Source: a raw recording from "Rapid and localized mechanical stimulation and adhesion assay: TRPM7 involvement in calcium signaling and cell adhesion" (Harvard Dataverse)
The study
The authors briefly vibrate the soft gel beside single human umbilical vein endothelial cells (HUVECs) with a glass probe and record intracellular calcium. One series varies the gel coating; another compares TRPM7 siRNA with non-targeting siRNA.

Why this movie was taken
It is one of many single-field recordings in the coating series, collected to compare coatings. Here the 20 kPa polyacrylamide gel had 5% of the normal fibronectin, without crosslinker; no siRNA. Left: DIC. Right: same field, YPet/ECFP ratio of the Cameleon sensor (higher = more calcium; log scale, blue <=1.5, cyan 2.0, green 2.7, yellow 3.7, red >=5). Brightness follows sensor fluorescence; colour in dim areas is unreliable. 40x widefield, 37 C; pixel size not recorded (about 0.4 µm, inferred). 18 unevenly spaced frames: 0, 30, 60, 90, 120, 213, 218, 223, 233 s, then every 10 s to 303, then 333 and 363 s. The stimulus (about 207 Hz, probe about 6 µm from the cell edge per the paper) fell in the unfilmed gap between frames 5 and 6; probe position is not logged. No bleach or drift correction.

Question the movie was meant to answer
Does the calcium ratio differ before and after the stimulus on this coating, and if so where and when?

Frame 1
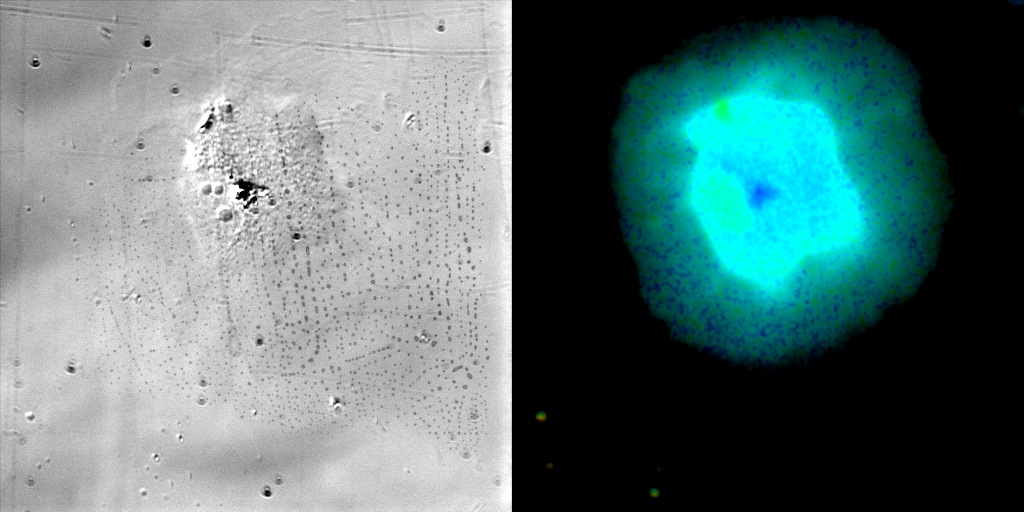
A single human endothelial cell is about to be tested for how it turns a mechanical jolt, delivered through its substrate, into a calcium signal. Integrins grip gel-bound fibronectin and link it to actin, so substrate vibration can pull on the cortex and membrane. Calcium could then enter through mechanosensitive channels, with TRPM7 a candidate in this study, or leave the ER through IP3 receptors, while pumps (SERCA, PMCA) normally keep the cytosol low. Cameleon reports this because calcium-bound calmodulin folds onto its partner peptide and raises FRET from ECFP to YPet. Sparse, uncrosslinked fibronectin probably weakens the mechanical link.

The cell appears to be at rest: the ratio sits near 2 across the thick body, with no wave or hot edge, although one frame cannot establish a stable baseline. An oval zone reading slightly higher may be the nucleus, and the dip beside it coincides with a dark mass in DIC, so it may be optical. Despite the sparse ligand, the cell has spread a broad, roundish lamella without a clear leading edge, so thin that DIC barely resolves it; its dim sensor signal makes ratios there unreliable. The dotted rows running under and beyond the cell are a fixed pattern of the imaging system, identical in fields filmed on other days, so they mark neither adhesions nor the gel.

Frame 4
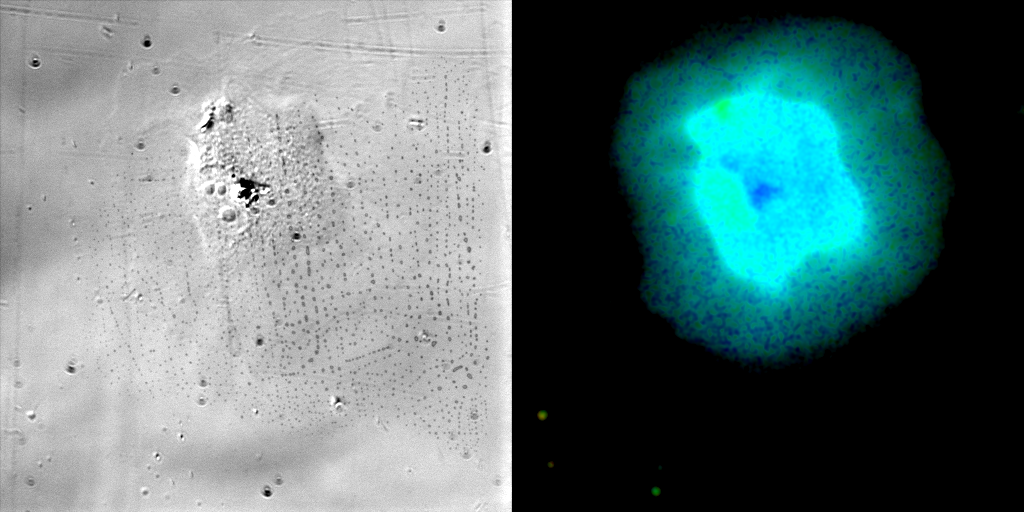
The cell is drawing in one stretch of its margin while its calcium stays at rest. This is the fourth frame, so the true time is 90 s and the stimulus has not yet come. The thin lamella on the flank beside the oval zone retreats steadily, by up to about 15 pixels (roughly 6 µm at the inferred scale), with most of the movement after 30 s. The margin next to it holds at a point, so the receding edge becomes concave, as expected where actomyosin pulls back an unanchored edge between surviving adhesions. Sparse fibronectin probably makes such local loss of grip easier, though spontaneous edge cycling would look the same.

No calcium rise accompanies this: the retreating flank and the thick body both stay near a ratio of 2, varying by about 1%, with pumps presumably balancing leak. A transient shorter than 30 s could be missed. Sensor brightness in the lamella does not fall, so there is no sign of bleaching.

The oval zone keeps its place and higher ratio, favouring a lasting compartment, probably the nucleus, over a local calcium event. Its offset could reflect sensor environment rather than more calcium. The dip likewise stays with the dark mass, supporting an optical cause.

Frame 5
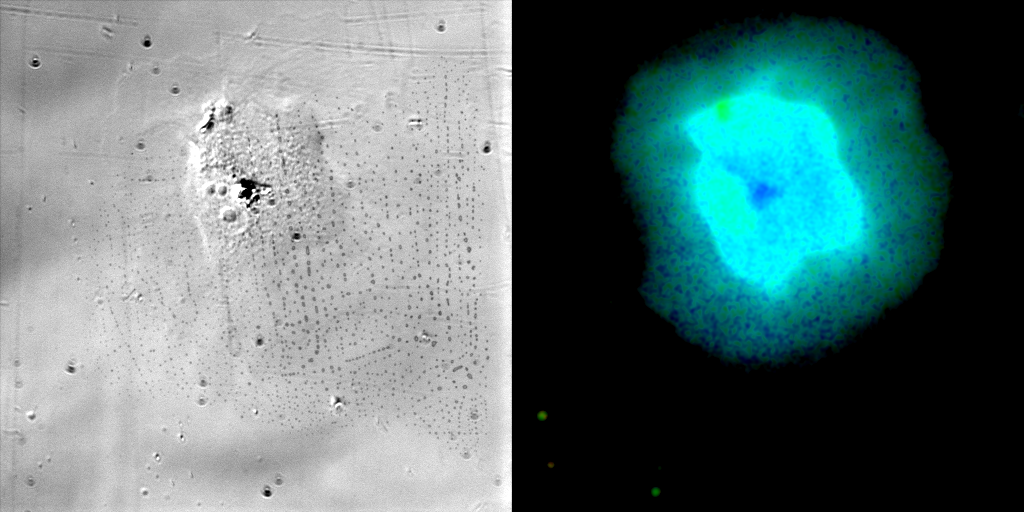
The cell keeps pulling in its flank right up to the stimulus gap, with calcium still near rest. This is the fifth frame (120 s), the last before the stimulus. In the last 30 s the margin beside the oval zone retreats by up to about 7 pixels more, for a total of about 22 (roughly 9 µm at the inferred scale), while the rest of the outline holds. The neighbouring corner stays put as a point, so it probably carries a surviving adhesion. Because this retraction precedes the stimulus, it is part of the cell's own baseline behaviour and cannot later be counted as a response.

The thick body stays close to a ratio of 2 with no spike or spreading wave, and the retreating flank shows no rise either. Influx and leak therefore still appear balanced by clearance, although brief transients between frames could be missed.

A small high-ratio spot at the body's upper edge has been present since the start at an almost constant value, and it lies by a refractile cluster in DIC. This favours autofluorescent or optically dense material over a calcium microdomain, though the ratio alone cannot decide. The oval zone also persists, but rounded bodies overlie it in DIC, so its nuclear identity remains probable rather than established.

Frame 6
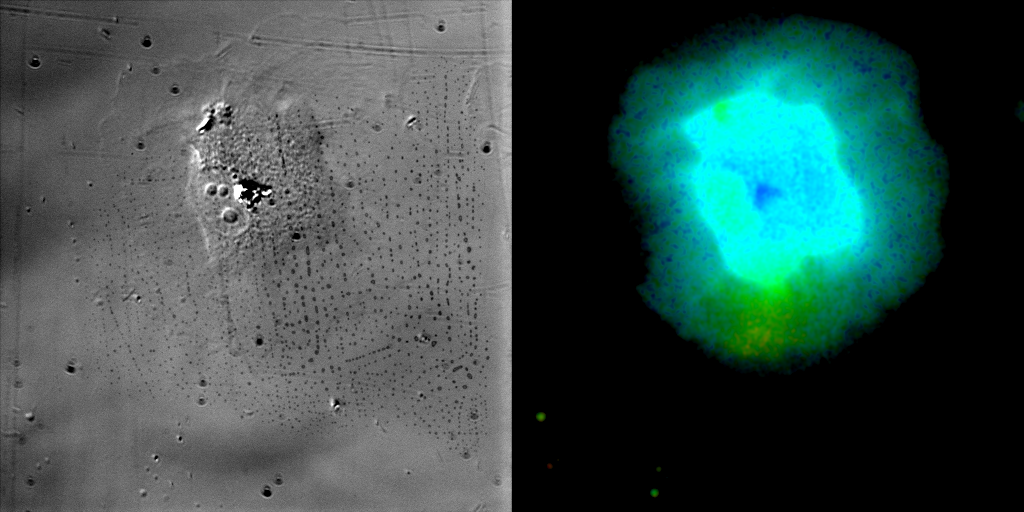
After the stimulus gap, the cell shows its first clear calcium rise, and it is local. This is the sixth frame (213 s). One sector of thin lamella, between the lower end of the thick body and the nearby cell margin, has gone from about 1.95 to about 2.7 on average and to about 3 at its core. The rise is highest in the outer lamella, just inside the margin, and fades toward the body, whose nearest tip is lifted slightly. Only about a tenth of the well-lit cell area stands more than 15% above its own baseline; the rest stays near 2, so no cell-wide wave is visible here.

Such a gradient suggests calcium entering at the periphery, probably through mechanosensitive channels such as TRPM7 near the probe, while buffers and pumps limit its spread. High membrane area per volume would amplify entry there. Local ER release remains possible, and the unlogged probe site leaves proximity unproven. The signal is dim, but the coherent patch far exceeds earlier speckle; a probe-related optical offset is not excluded. The frame may catch a growing or decaying response.

The flank that was retreating before the stimulus has moved only slightly further in 93 s, so that retraction has slowed or stopped, and it lies to one side of the calcium patch. Elsewhere the cell remains spread.

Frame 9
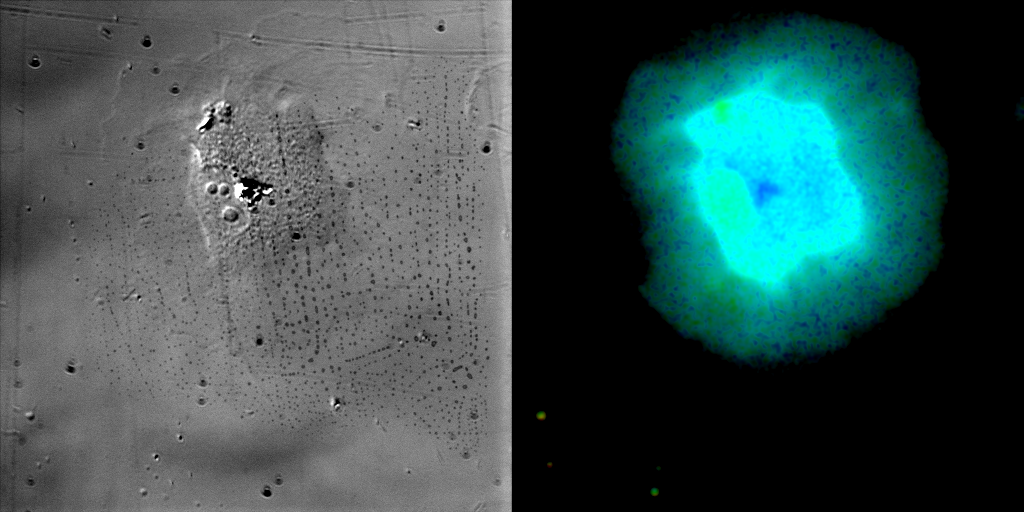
The cell is clearing its local calcium rise and returning almost to rest. By true time this is 213 to 233 s. The lower lamella falls from about 2.7 to 2.4, 2.2 and then slightly above 2, with a time constant near 10 s: about 60% of the excess is gone in the first 10 s and nearly 90% by 20 s. The adjoining tip of the body falls too, so the sixth frame probably caught a response already decaying, its peak lost in the gap.

The decay is lopsided. The core and the far side fade quickly, while the lamella toward the retracted flank holds a small excess of 8-9% until 223 s, so the weak remainder at 233 s lies over on that side. Calcium spreading sideways along the thin margin would do this, as would slower clearance there; a little lingering entry is not excluded. No wave invades the body. Most entry has therefore probably stopped while PMCA, SERCA and dilution remove the calcium.

Failure to spread argues against regenerative, cell-wide ER release; in other HUVECs on vibrated gels, depleting the ER or blocking phospholipase C turned global rises into mainly local ones (PMC3203865). The recovery weakens a fixed optical offset and a lasting membrane tear, but cannot identify TRPM7.

The oval zone stands out slightly more in the last two frames, a change too small to call nuclear calcium entry. The cell remains spread, the flank's notch unchanged.

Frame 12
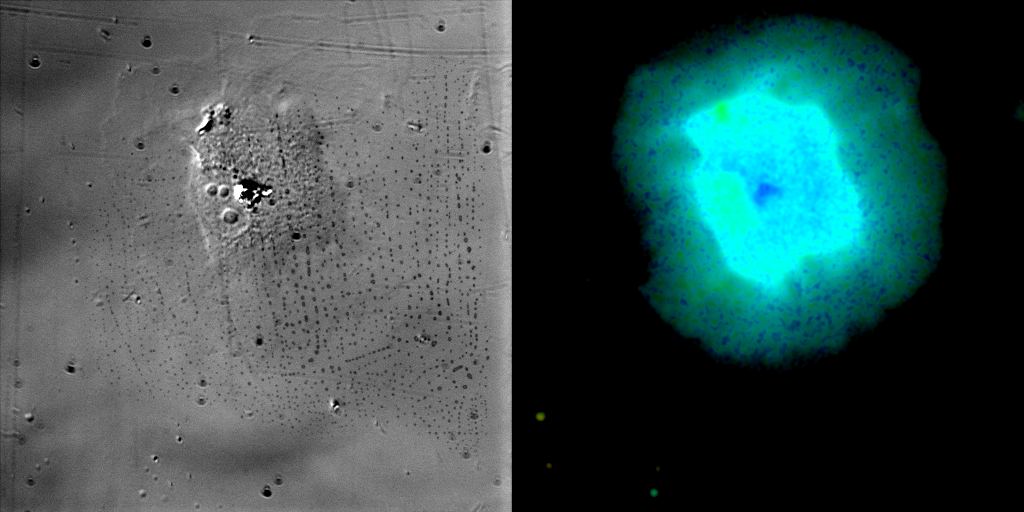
The cell has almost finished clearing its local calcium rise and is back near rest. By true time this is 233 to 263 s. The excess in the main responding sector falls from about 13% of its first value to about 5% by 253 s, leaving the ratio close to 2. That is roughly what a single clearance process with a time constant near 10 s would leave, as expected when pumps and dilution work on a shrinking excess; the sensor's own calcium unbinding may add to any tail.

At 263 s the lamella between that sector and the retracted flank brightens again by about 4%, in the same place that held the last remainder. This is several times the usual variation there, but it fills a single frame and is about a tenth of the first response, so it may be a small local puff of calcium or a thickness or focus change at a thin, dim edge. No wave or repeated spiking follows within these frames, so neither strong sustained entry nor cell-wide ER release is evident. A lasting membrane wound now looks unlikely.

The oval zone's slight extra contrast softens again, and the body interior stays within about 1%. The cell remains spread, with no evident contraction following the transient.

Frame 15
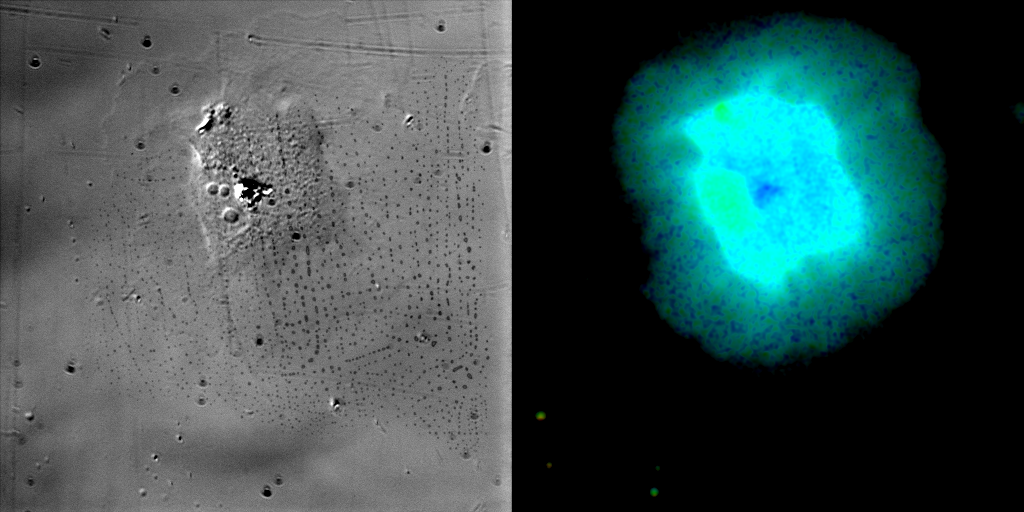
The cell holds its calcium near rest, with clearance again balancing leak; by true time this is 263 to 293 s. The formerly responding lower lamella stays close to 2 and now resembles the rest of the thin margin, and the faint extra signal toward the retracted flank is largely gone after one frame. There is no new hot edge or wave. Eighty seconds after the first post-stimulus frame, the response therefore looks like a single main local transient. Strong entry has not persisted, and any store refilling is too small or slow to register.

The oval zone climbs by about 2% from 263 to 293 s and its boundary sharpens, while the surrounding body does not change. A bounded compartment fits a nucleus, but a selective nuclear calcium rise would be unexpected, since nuclear and cytosolic calcium track each other closely in other cells (PMC8467696). A change in cell thickness or focus over the nucleus is possible, although DIC detail does not become crisper over these frames.

The dark mass and the bodies beside it keep their arrangement apart from movement shared with the whole cell. The cell stays spread, and the notch in its flank holds, without further visible retraction.

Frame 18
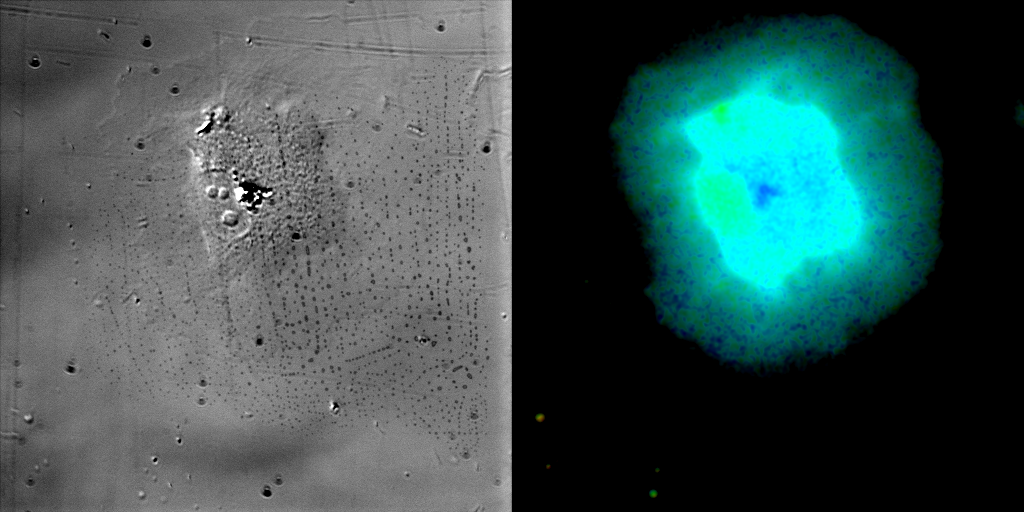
The cell stays near resting calcium to the end of the recording, 293 to 363 s by true time, with pumps still matching leak. The lower lamella that responded remains near 2, like the rest of the margin, and the thick body shows no wave or second spike. The last two intervals are 30 s, however, so a brief transient could be missed.

Within this sampling, the cell made one main local response, already present at 213 s and nearly cleared by 253 s. That fits brief entry at the periphery, probably through mechanosensitive channels, without regenerative ER release. The route, the true peak and the contribution of sparse fibronectin cannot be settled from this cell alone.

The oval zone goes on climbing, from about 2.12 to 2.17, the highest it has read, while the body around it rises by only about 1%. A fixed difference in sensor environment cannot by itself explain a climb; a slow change in the nucleus's thickness or the cytoplasm over it, or a small slow nuclear calcium rise, remain open.

The cell remains spread. The concave flank that formed before the stimulus does not deepen, its upper end refills slightly, and the thin point beside it draws in by a few micrometres, so neither the stimulus nor the calcium rise led to a general retraction.

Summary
The endothelial cell grips sparse gel-bound fibronectin, probably through integrins, so substrate vibration can pull on its cortex and membrane. Calcium can then enter through channels or leave the ER, while pumps and buffers restore the resting level; the Cameleon ratio reports the balance.

From 0 to 120 s the cell rested near a ratio of 2, with no spike or wave at 30 s sampling, while one flank of its lamella drew in by up to about 22 pixels (roughly 9 µm at the inferred scale). At 213 s, the first frame after the stimulus gap, one sector of thin lamella beyond the lower tip of the thick body averaged about 2.7, with a core near 3 just inside the margin. The excess decayed with a time constant near 10 s: about 60% was gone by 223 s and nearly 90% by 233 s, the remainder lying toward the retracted flank. A faint one-frame rise of about 4% appeared there at 263 s; otherwise the sector stayed near 2 to 363 s.

The response fits brief peripheral entry, probably through mechanosensitive channels, followed by pumping and dilution without regenerative ER release. The flank retraction preceded the stimulus and went little further afterwards; the cell remained spread.

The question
Partly answered. Yes, the ratio differs before and after the stimulus, but locally and briefly. Frames 1-5 (0-120 s) show the lower lamella at about 1.95; frame 6 (213 s) shows it at about 2.7 on average; frames 7-9 (218-233 s) show the fall, and by frame 11 (253 s) it is near baseline. At frame 6 only about a tenth of the well-lit cell area is more than 15% above its own baseline; most of the thick body and remaining lamella change little.

Onset and true peak lie in the 93 s unfilmed gap, the signal there is dim, and the probe site is unlogged. Stimulus causation is therefore likely but unproven, without an unstimulated control. One cell cannot show what this coating does, nor implicate TRPM7.

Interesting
1. The calcium rise stayed in one lamella sector and barely reached the body. Strong buffering and pumping, or too little calcium to recruit IP3 receptors, could confine it. In earlier work on vibrated gels most HUVECs responded globally, and ER depletion or phospholipase C block made responses mainly local (PMC3203865). Another cell on this coating also responded locally and briefly, whereas one on full fibronectin carried the rise across its length; two cells cannot establish a coating effect. I am fairly confident of the confinement at the frames sampled, but not of its cause; an earlier spread may be lost in the gap. Test: image continuously through the stimulus, with calcium-free medium or ER depletion.

2. The oval zone kept a higher ratio throughout and climbed by about 5% from 253 s to the end, while the body around it rose only about 1%. It is probably the nucleus, and the rounded bodies overlying it could be nucleoli, though vacuoles are possible. Sensor environment may explain the standing offset but not the climb, for which thickness, focus or a slow nuclear calcium change remain open. Test: a DNA dye, plus a calcium-insensitive sensor.

3. One flank retracted before the stimulus, without a detectable calcium rise, and left a concave edge beside a held point. Local loss of adhesion on sparse ligand, with actomyosin pulling the edge in, is a likely but untested cause. Later, the last of the calcium lingered next to this flank, which may be coincidence. The retraction is clear; the causes are guesses. Test: paxillin imaging with traction microscopy, with and without myosin inhibition.

